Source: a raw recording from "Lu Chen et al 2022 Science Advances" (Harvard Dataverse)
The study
Six awake, head-fixed mice were each imaged in six sessions: air, heat or von Frey filament stimuli to the face, with full whiskers or none. A miniscope recorded cortical calcium while a camera filmed behaviour; the authors' code scores stimuli, whisking and wiping. Other mice had fibre photometry.

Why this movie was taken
It is one short excerpt of one session, not chosen for what it shows. Mouse c2h5 (C57), whiskers trimmed off, is on a wheel. Synapsin-GCaMP6f reports calcium in layer 2/3 of barrel cortex, around the C2 barrel (one-photon Inscopix). A halogen lamp gives noxious radiant heat to the whisker pad; lamp on in frames 21-45 (121.7-126.7 s) and 120-144 (141.4-146.4 s), judged from camera brightness. Left: smoothed local dF/F, broad background changes subtracted (black = each pixel's 30th percentile, white = +6.3%); vessel outlines can come from motion or blood volume. Top right: raw fluorescence, same field, half size. Bottom right: mouse, log contrast, nearly dark with the lamp off; whisk cycles not resolved. 160 frames, 0.2 s each (mean of 4 at 20 Hz), 117.7-149.7 s of 26 min. Brain panels are rigidly motion-corrected, contrast fixed. Camera sync is approximate: sub-second lags are unreliable. Pixel size unknown.

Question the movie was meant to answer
Does calcium activity in barrel cortex, or the mouse's visible behaviour, change around noxious facial heat without whiskers, and if so where and when?

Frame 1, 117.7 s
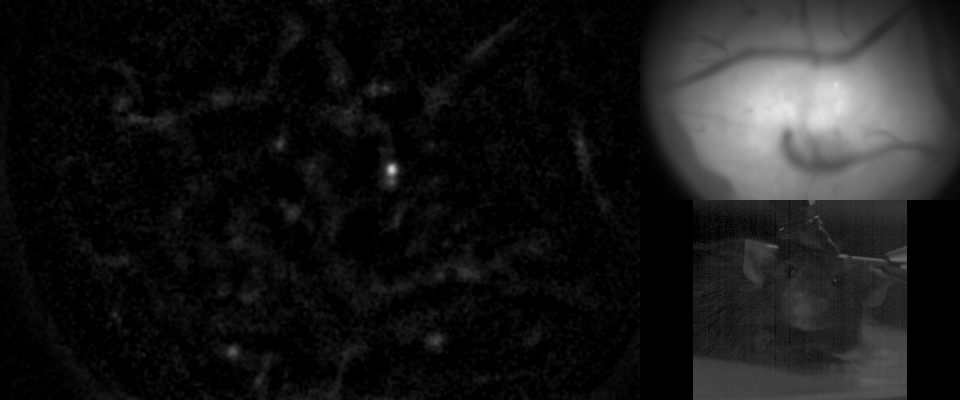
The system is the face-to-cortex pathway of an awake mouse. Heat-sensitive trigeminal endings in the whisker-pad skin signal through the brainstem and thalamus to barrel cortex, which normally also receives touch from the whisker follicles and signals related to whisker movement. With the whiskers trimmed off, their contact with objects is largely removed, but the skin, follicle nerves and facial muscles remain. The lamp therefore tests whether noxious heat, or the behaviour it provokes, changes activity in layer 2/3 around the C2 barrel. Firing lets calcium into neurons, and GCaMP6f brightens within a fraction of a second and fades more slowly, so each transient reports recent spiking rather than single spikes.

The lamp is still off, and the cortex shows sparse ongoing activity, as is typical of layer 2/3 in other work. One compact, soma-like spot near the centre of the field is strongly active, probably one neuron or a tight pair, while a few weaker spots lie scattered toward the edges. The faint streaks following surface vessels more likely reflect blood volume or brain motion than firing. The mouse faces the camera with its ears and snout just discernible and no forepaw visible at the face; one frame cannot show whether it is whisking or running.

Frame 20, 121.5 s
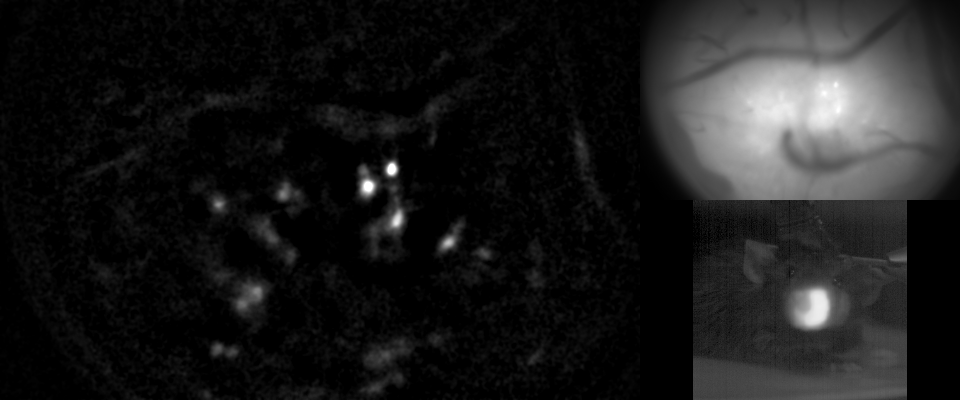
Layer 2/3 shifts from sparse, unsynchronised firing to shared activity in scattered groups of neurons. Until about 120.3 s, cells fire largely independently: one near the lower edge flares and fades as a close neighbour joins it, while the central cell's earlier transient decays. By 120.9 s several separate groups brighten. By 121.5 s the strongest activity is in a central cluster that includes the original cell, now firing anew; these cells also stand out in raw fluorescence, which supports real calcium entry.

The lamp has just begun to glow at the face, but the first rise seems to precede it. Approximate camera sync prevents a firm order. Skin usually needs time to warm to noxious levels, so a heat-pain response is unlikely to explain the onset. The mouse shows no visible shift of ear, flank or forepaw, so a gross movement is also an unlikely cause. Unresolved whisker-pad movement, arousal, a lamp-associated cue or spontaneous activity remain possible.

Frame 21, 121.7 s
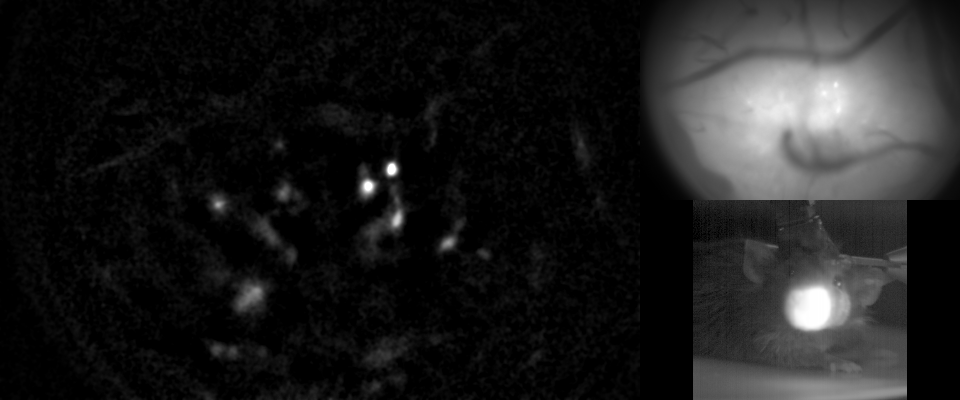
Layer 2/3 does not add a clear group response as the lamp brightens; the groups already active at 121.5 s carry on or begin to fade. The two brightest central cells stay strong, while the cell on one flank and the patches near the lower edge dim slightly. One cell on the opposite flank is a little brighter, so the shared event is already giving way to turnover. GCaMP6f decay alone could sustain much of the rest over 0.2 s, although continued firing in the central pair is possible.

Radiant heat has only begun to load the skin, because the lamp is still ramping up and skin probably lags behind the light, so heat-sensitive trigeminal endings may not yet be firing strongly. The light now reveals a forepaw low down near the wheel, with none visible at the face, so there is no wiping. The saturated round glow may be the lamp itself or the skin it lights, so the whisker pad cannot be read directly.

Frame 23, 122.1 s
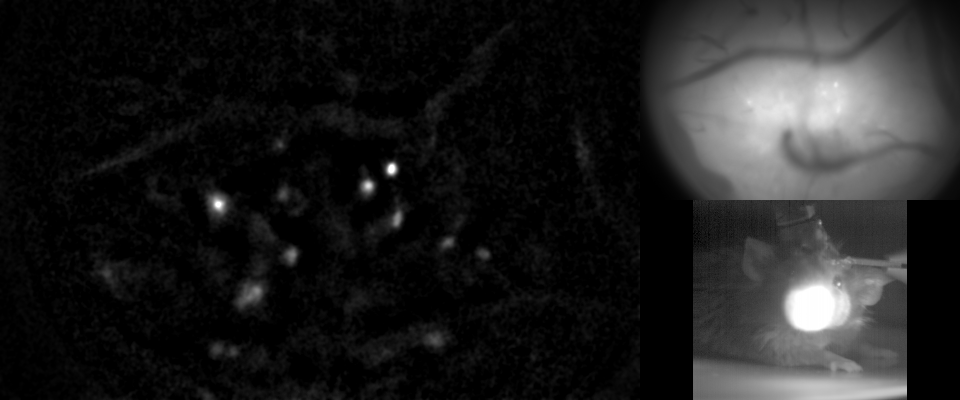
Layer 2/3 activity changes hands from cell to cell instead of rising as a whole. In the central cluster, the lower cell of the bright pair and the cells beside and below it fade over 0.4 s, as expected when firing slows and calcium is cleared, while the upper cell stays strong. Meanwhile a cell on the opposite flank brightens steadily and a smaller one between it and the cluster also rises, so both have probably fired again.

These rises follow lamp onset, but so few cells, with others fading, resemble the pre-lamp turnover and do not establish a heat response. Streaks along the vessels strengthen slightly, probably from motion or blood volume.

The mouse begins to move: its flank fur and one ear shift upward by 122.1 s, about 0.6 s after the lamp first glows, following several seconds of stillness. This could be orienting, startle or early discomfort, since light and the first warmth arrive together. The visible forepaw still rests low by the wheel, so neither stepping nor wiping has begun.

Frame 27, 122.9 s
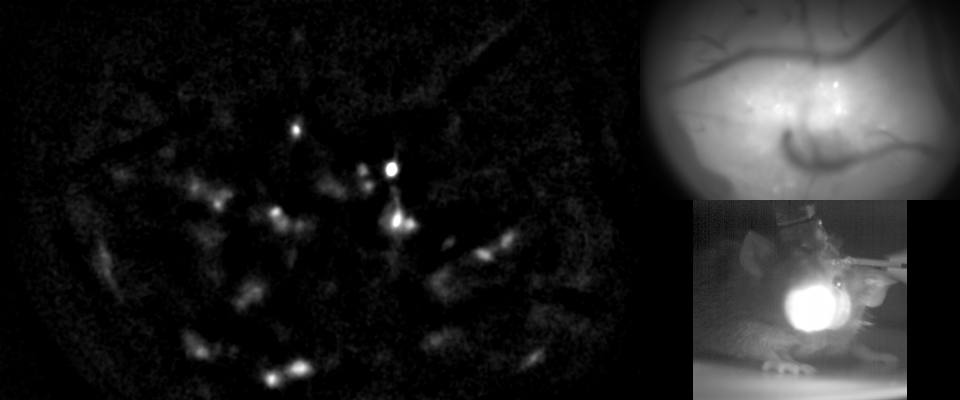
Layer 2/3 now enters a second shared event, with scattered neurons joining within about 0.4 s. Until 122.5 s turnover stays sparse: the flank cell fades while one on the opposite side flares. From 122.7 s a top cell, the group below the persistent bright cell, a small group between that cluster and the fading flank, and a pair at the lower edge all brighten, most growing by 122.9 s. This scatter suggests many cells sharing an input, rather than activity spreading outward from one site.

The rise comes about 1.2 s after lamp onset, when warming skin could plausibly be driving trigeminal heat endings. However, it also follows the mouse's own movement by about half a second: a forepaw is drawn back from 122.3 s and steps again by 122.9 s, while one ear keeps rising. In other mice, about a third of barrel-cortex layer 2/3 neurons become more active when running starts, even without touch (PMC6565743). Movement, accompanying whisking or arousal could therefore drive these cells as well as heat. The similar pre-lamp event shows that heat is not required. No paw reaches the face.

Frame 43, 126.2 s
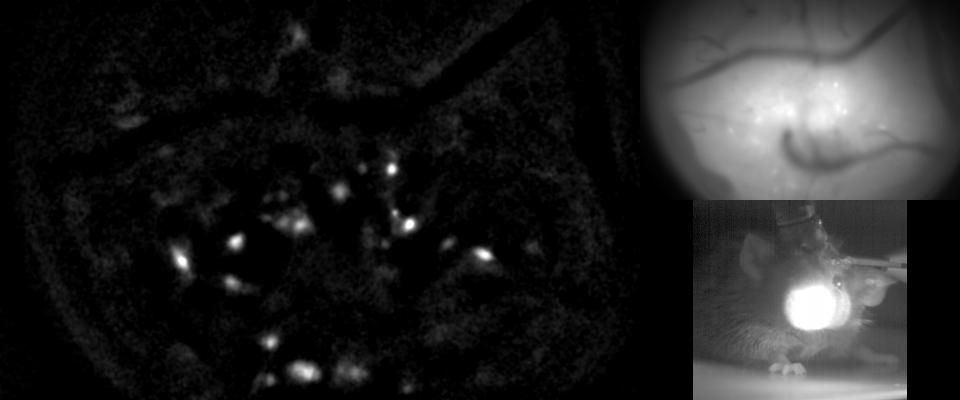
Layer 2/3 builds its second shared event to a broad peak near 123.9-124.5 s, then keeps it going with a changing set of cells. The early top cell fades while others between the centre and both flanks brighten. From 124.7 s many decline, but a lower cell peaks near 125.1 s, and a far-flank cell builds from 125.3 s to its own peak near 126.2 s. Several cells stay bright for over two seconds, against a GCaMP6f half-decay of a few tenths of a second in other cortex (PMC4177405), so they probably keep firing.

The mouse sets its forepaw down in a more rearward position by about 123.3 s, with body movement subsiding by about 124.7 s, then holds nearly still with the ear raised and no paw at the face. The rise and peak therefore overlap movement, while the later activity outlasts it. Skin heating, arousal or unresolved whisker-pad movement remain possible, and the stillness could be bracing.

Surface vessels themselves darken by roughly 2-3% between 123.7 and 124.5 s while neighbouring tissue stays almost steady. Vessel dilation after the activity or arousal is a plausible reason, although motion could contribute.

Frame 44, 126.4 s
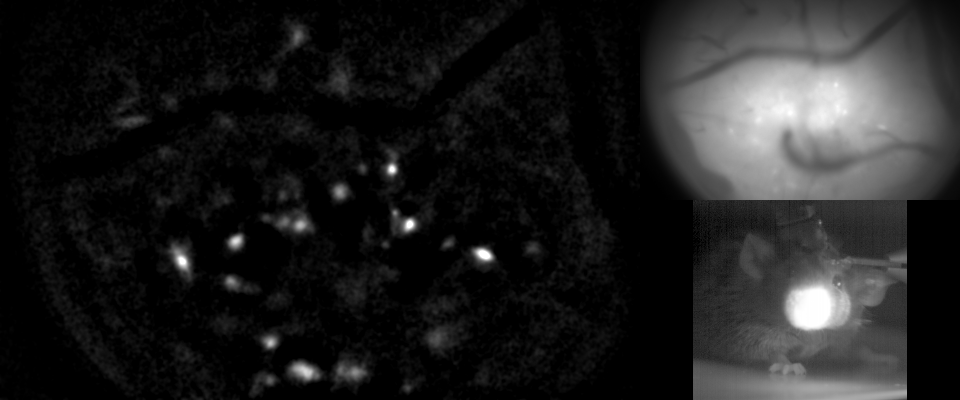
Layer 2/3 stays in the late phase of its second shared event, with nearly the same cells active and no new burst as the heat exposure nears its end. The far-flank cell that flared by 126.2 s remains bright, and the cell on the opposite flank and the central pair hold, while the mid-field group dims slightly. Over 0.2 s, GCaMP6f decay could sustain much of this, so continued firing cannot be read from this step alone. A faint, diffuse patch appears toward the lower flank, too weak to count as a newly recruited cell without seeing it persist.

The mouse keeps its forepaw planted and its ears in place, with no paw at the face. After almost five seconds of radiant heat, the skin is probably warm, yet no wiping has appeared. The fur looks a little dimmer, perhaps because the lamp is starting to fade, so the slight blurring of the other forelimb is not clear evidence of movement.

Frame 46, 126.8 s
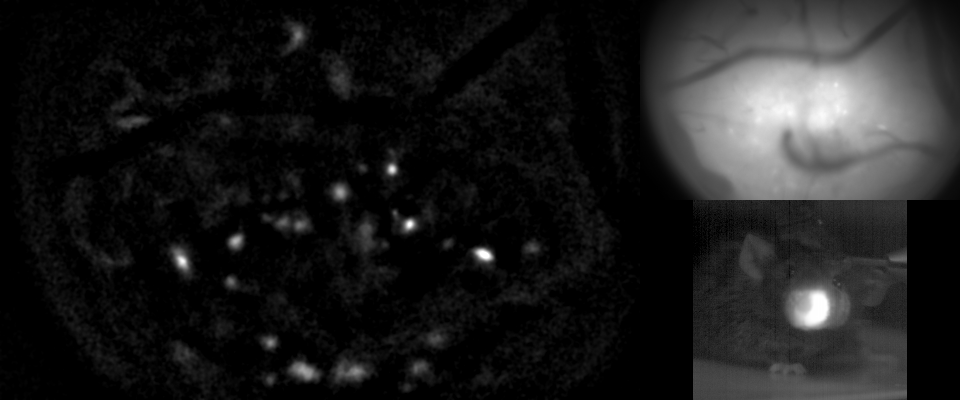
Layer 2/3 lets its second shared event wane cell by cell as the lamp goes out, with no abrupt drop or broad rebound. The mid-field group, the small cell below it and the cells toward one flank dim over 0.4 s, consistent with slower firing and calcium clearance. The opposite-flank cell stays bright and the lower-edge pair persists, so decline is uneven. A weak patch rises near the lower edge and a diffuse one appears near the centre; the latter could be out-of-focus neuropil or a motion or blood-volume effect. The faint lower-flank patch noted earlier dims, so it was not a sustained recruitment.

The lamp's remaining glow is fading, but skin probably holds its heat longer than the light lasts, so trigeminal drive need not stop at once. This early decline therefore cannot be assigned to the end of heating. The mouse keeps its ear and planted forepaw in place, with no wiping visible before the scene darkens.

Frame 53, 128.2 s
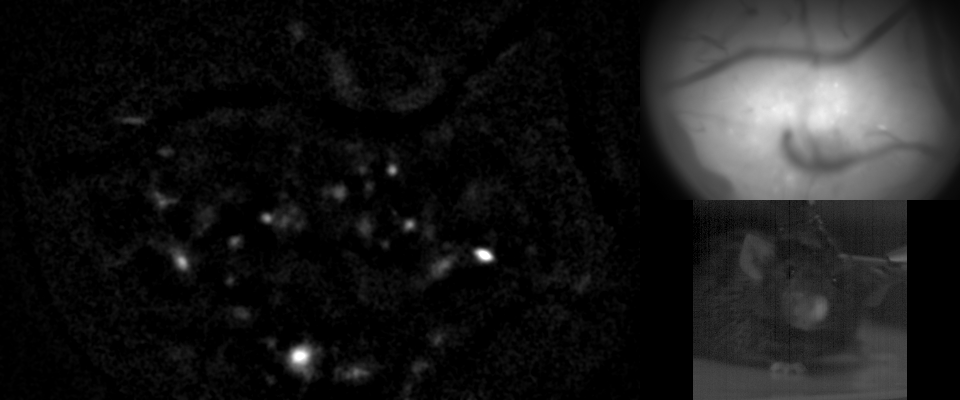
Layer 2/3 finishes its second shared event and returns to sparse turnover, with most cells fading while a few fire on their own schedules. The central pair, the lower-edge patches and one flank cell dim over about a second, as expected when firing slows and GCaMP6f decays. Against that trend, a small mid-field cell flares by 127.2 s and then declines, and a compact cell at the lower edge rises from about 127.2 s to become the brightest by 127.8 s. It lies slightly off the centre of the earlier pair, so it is probably a neighbour joining in. The opposite-flank cell also stays strong, probably by continued firing.

The lamp's glow fades over more than a second, so heating tapers rather than stops. Two isolated rises do not make a shared response to heat offset. The mouse keeps its forepaw planted and its ears still and does not wipe, so the end of this exposure brings no visible movement. The curved streaks along the upper vessel probably reflect motion or blood volume.

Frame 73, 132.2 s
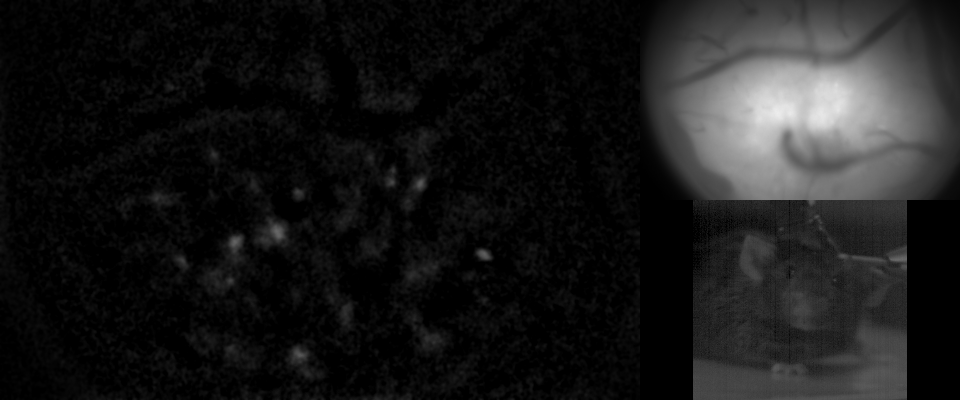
Layer 2/3 settles into weak, sparse firing over the four seconds after the second shared event, with no delayed group response as the heated skin presumably cools. The two strongest cells, at the lower edge and on the opposite flank, dim gradually. That decline outlasts simple GCaMP6f decay, so they probably keep firing at falling rates. Meanwhile single cells or small groups take brief turns: a lower-flank patch flares near 129.6 s and is nearly gone by 130.8 s, when a cell near the centre brightens. By 131.6 s its neighbour and a few scattered cells rise modestly, then mostly weaken.

The lamp's afterglow disappears by about 129.6 s, yet the mouse keeps its forepaw planted and its ears nearly still, with no wiping. Quiet cortex alongside a still mouse fits loss of heat drive, lower arousal or less whisker-pad movement equally well. Upper vessels turn from dark to faintly bright and partly back again, suggesting shifting blood volume or motion rather than firing.

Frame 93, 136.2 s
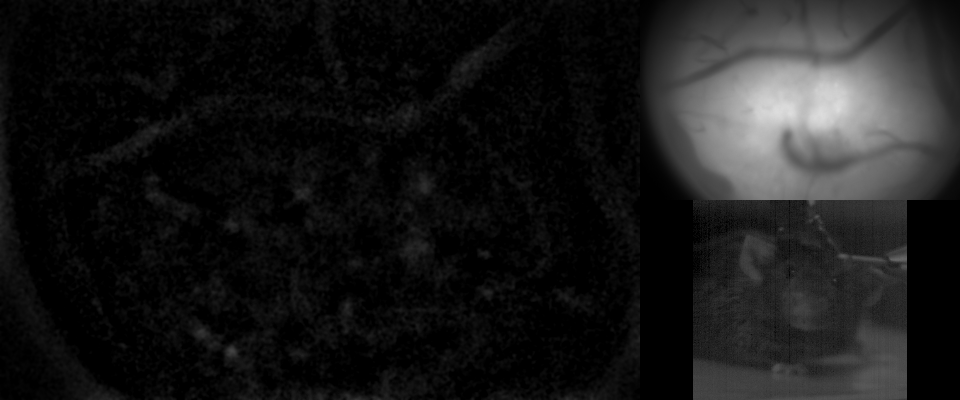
Layer 2/3 sinks to its quietest state so far in this excerpt, with only brief, separate turns by a few cells. The scattered low-level activity at 132.2 s thins by 132.8 s. A mid-field cell on one flank then flares near 133.6 s beside a weaker neighbour. Near 134.5 s a lower-edge cell peaks, at the same site that flared around 118.1 s. Both fade over the next one to two seconds, as expected when a short bout of spiking ends and GCaMP6f decays. The long-lasting opposite-flank cell keeps weakening until it nearly disappears by 136.2 s, so its prolonged firing has probably stopped.

The mouse stays planted with no wiping and no detectable body movement. Nearly ten seconds after lamp-off, this quiet argues against a lasting after-response to heat. Upper vessels brighten against the tissue from 134.8 s, perhaps because they narrow as demand or arousal falls, but dimming neuropil or motion could produce the same relative change.

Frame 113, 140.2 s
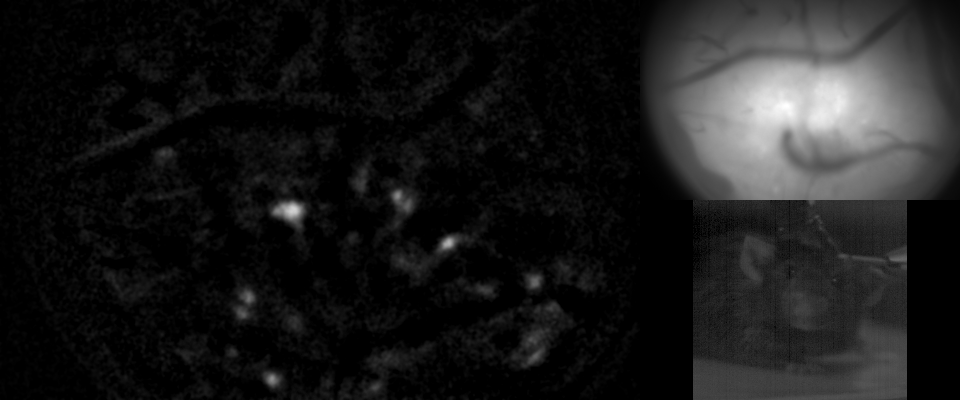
Layer 2/3 moves from its quiet state into a third shared event while the lamp is still off, and it does so in two steps. Until 138.8 s, only weak cells take brief turns: one mid-field cell and one at the lower edge flare near 137.6 s and fade. At 139.0-139.2 s about five widely separated cells brighten together, then dim by 139.6 s. From 139.8 s a larger recruitment follows, from the strengthening central cluster to the far flank by 140.2 s. Raw fluorescence over the centre also rises by about 5% between 139.6 and 140.4 s, so neuropil probably joins in.

The mouse breaks its long stillness at about 139.2 s: the forepaw shifts forward on the wheel in a single step and the flank fur moves with it, after which the paw stays planted. No paw is visible at the face. The first cells light up at about the same moment, too close to order given the approximate sync, and the larger recruitment follows about 0.6 s later. Movement, arousal or accompanying whisking could drive this event, whereas current heat cannot, which weakens a heat-specific reading of the second event. The upper vessel turns from bright to dark against the tissue while its own raw signal does not fall, so brighter neuropil fits better than dilation.

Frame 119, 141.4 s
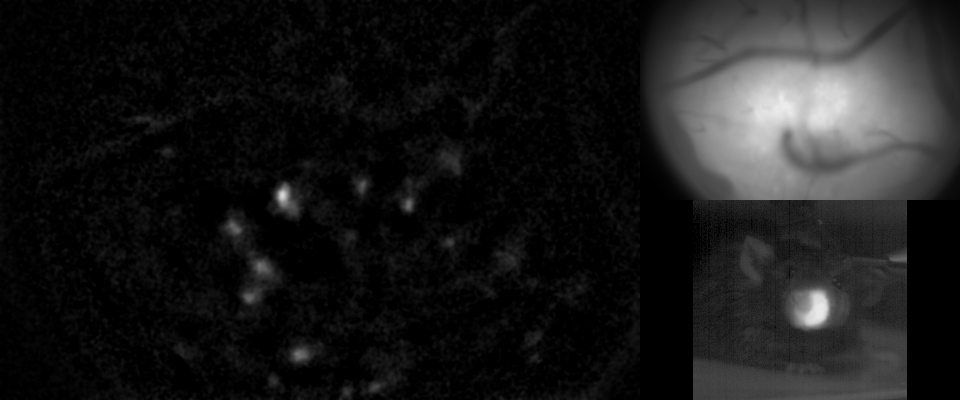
Layer 2/3 carries its third shared event past its peak before the lamp comes on, so current heat cannot have started it. The central cluster and two cells beside it stay strong through 140.6-140.8 s, while the far-flank group fades within about half a second. A lower cell takes its turn from 140.6 s and remains bright, so participation is staggered across cells rather than a single synchronous volley. By 141.4 s most of the early cells have dimmed, but a small group below the central cluster brightens. Two of its members were already active at 141.2 s, and the skin has had almost no time to warm, so this is probably continued turnover rather than a heat response.

The mouse keeps its forepaw planted throughout and does not wipe, so this activity outlasts the brief step that came at about 139.2 s. The upper vessel's dark outline fades as the event wanes, supporting the earlier view that neuropil contributed to it. This second heat exposure therefore begins on a cortex that is already active.

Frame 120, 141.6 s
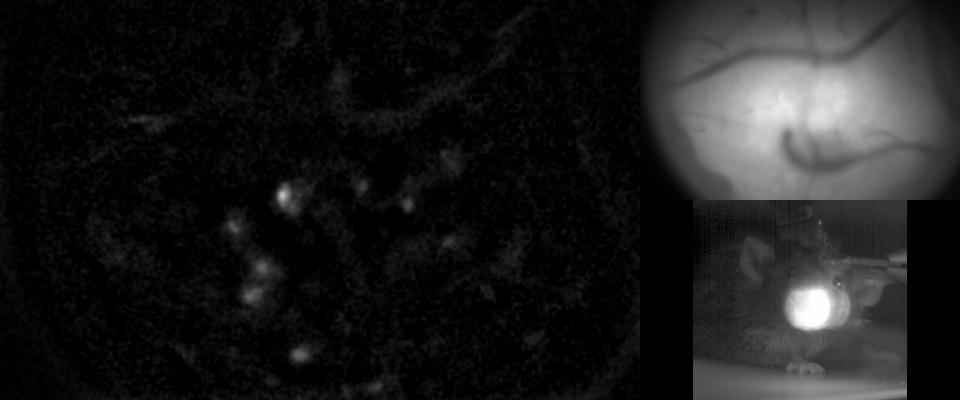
Layer 2/3 keeps winding down its third shared event as the lamp brightens, and no new group of cells responds to the light. The same cells remain active. The central cell and two cells toward the flank dim, while the small group below the centre roughly holds, its lowest member perhaps slightly brighter. Over 0.2 s, GCaMP6f decay with a little continued firing would explain this. The onset of strong light therefore evokes no obvious immediate response, matching the first exposure, although approximate sync limits how tightly this can be read.

The lamp is still ramping up and the skin has barely begun to warm, so heat-sensitive trigeminal endings are probably not yet strongly driven. The better-lit mouse has its near eye open, its ear in about the same position and its forepaw planted with digits spread, with no wiping. The upper vessel turns faintly bright against the tissue, probably because surrounding neuropil is dimming or the brain moved slightly.

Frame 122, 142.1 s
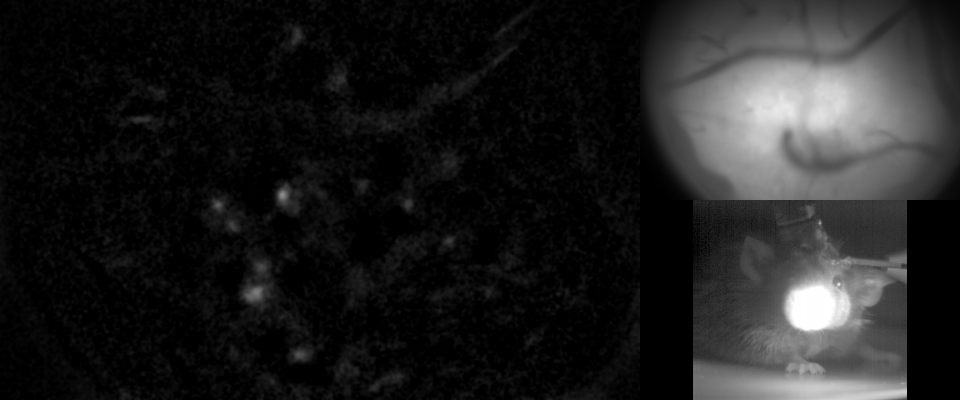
Layer 2/3 lets its third shared event ebb while one or two cells join, so sparse turnover continues instead of a heat-locked group response. The bright central cell and the cells toward the opposite flank dim over about half a second, consistent with slower firing and GCaMP6f decay. The lowest member of the small group below the centre holds, probably with some continued spiking. Against this decline, a new cell beside the fading near-flank cell lights up by 142.1 s, and a weak spot near the top edge strengthens slightly. So few additions could easily be spontaneous, although early drive from warming skin is not excluded.

The lamp's glow still grows, so heating is still ramping up. The mouse keeps its eye open, its ears nearly still and its forepaw planted, with no wiping, so visible behaviour gives no sign yet that the heat is aversive.

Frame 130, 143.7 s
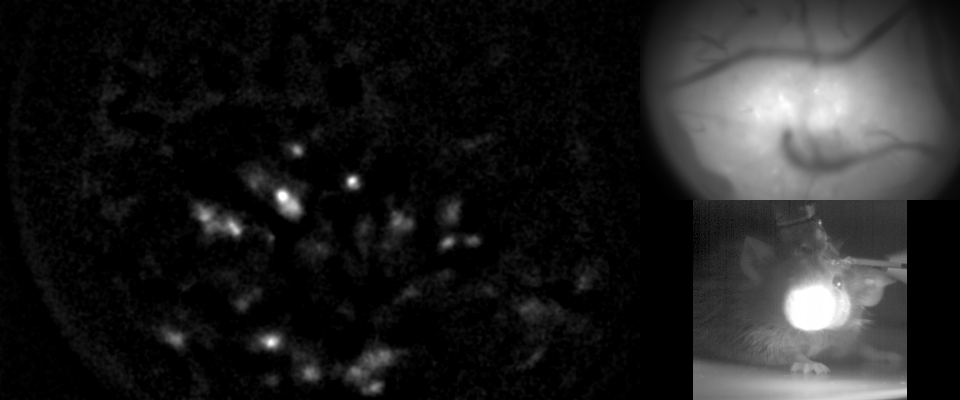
Layer 2/3 enters a fourth shared event about 1.5 s into the lamp exposure, while the group below the centre left from the third event fades. Cells join in sequence: a pair on one flank brightens at 142.9 s and peaks near 143.1 s, when a compact mid-field cell flares. By 143.5-143.7 s the central cluster, the opposite-flank group and several lower-edge cells have joined, as the first pair already declines. Raw fluorescence shows brighter central spots, supporting real calcium entry. Staggered recruitment at separate sites again suggests shared drive reaching cells with different thresholds, rather than a spreading wave.

Both exposures have now been followed within 1-1.5 s by a shared event, as warming skin could produce. Yet two similar events began without established heating, so two trials cannot exclude coincidence. The planted forepaw also shifts slightly at about 142.3 s, roughly 0.8 s after the lamp first glows and 0.6 s before the rise. The first exposure brought the same order of lamp, movement and cortical event, with a much larger movement, so movement, whisking or arousal could again contribute. No paw reaches the face.

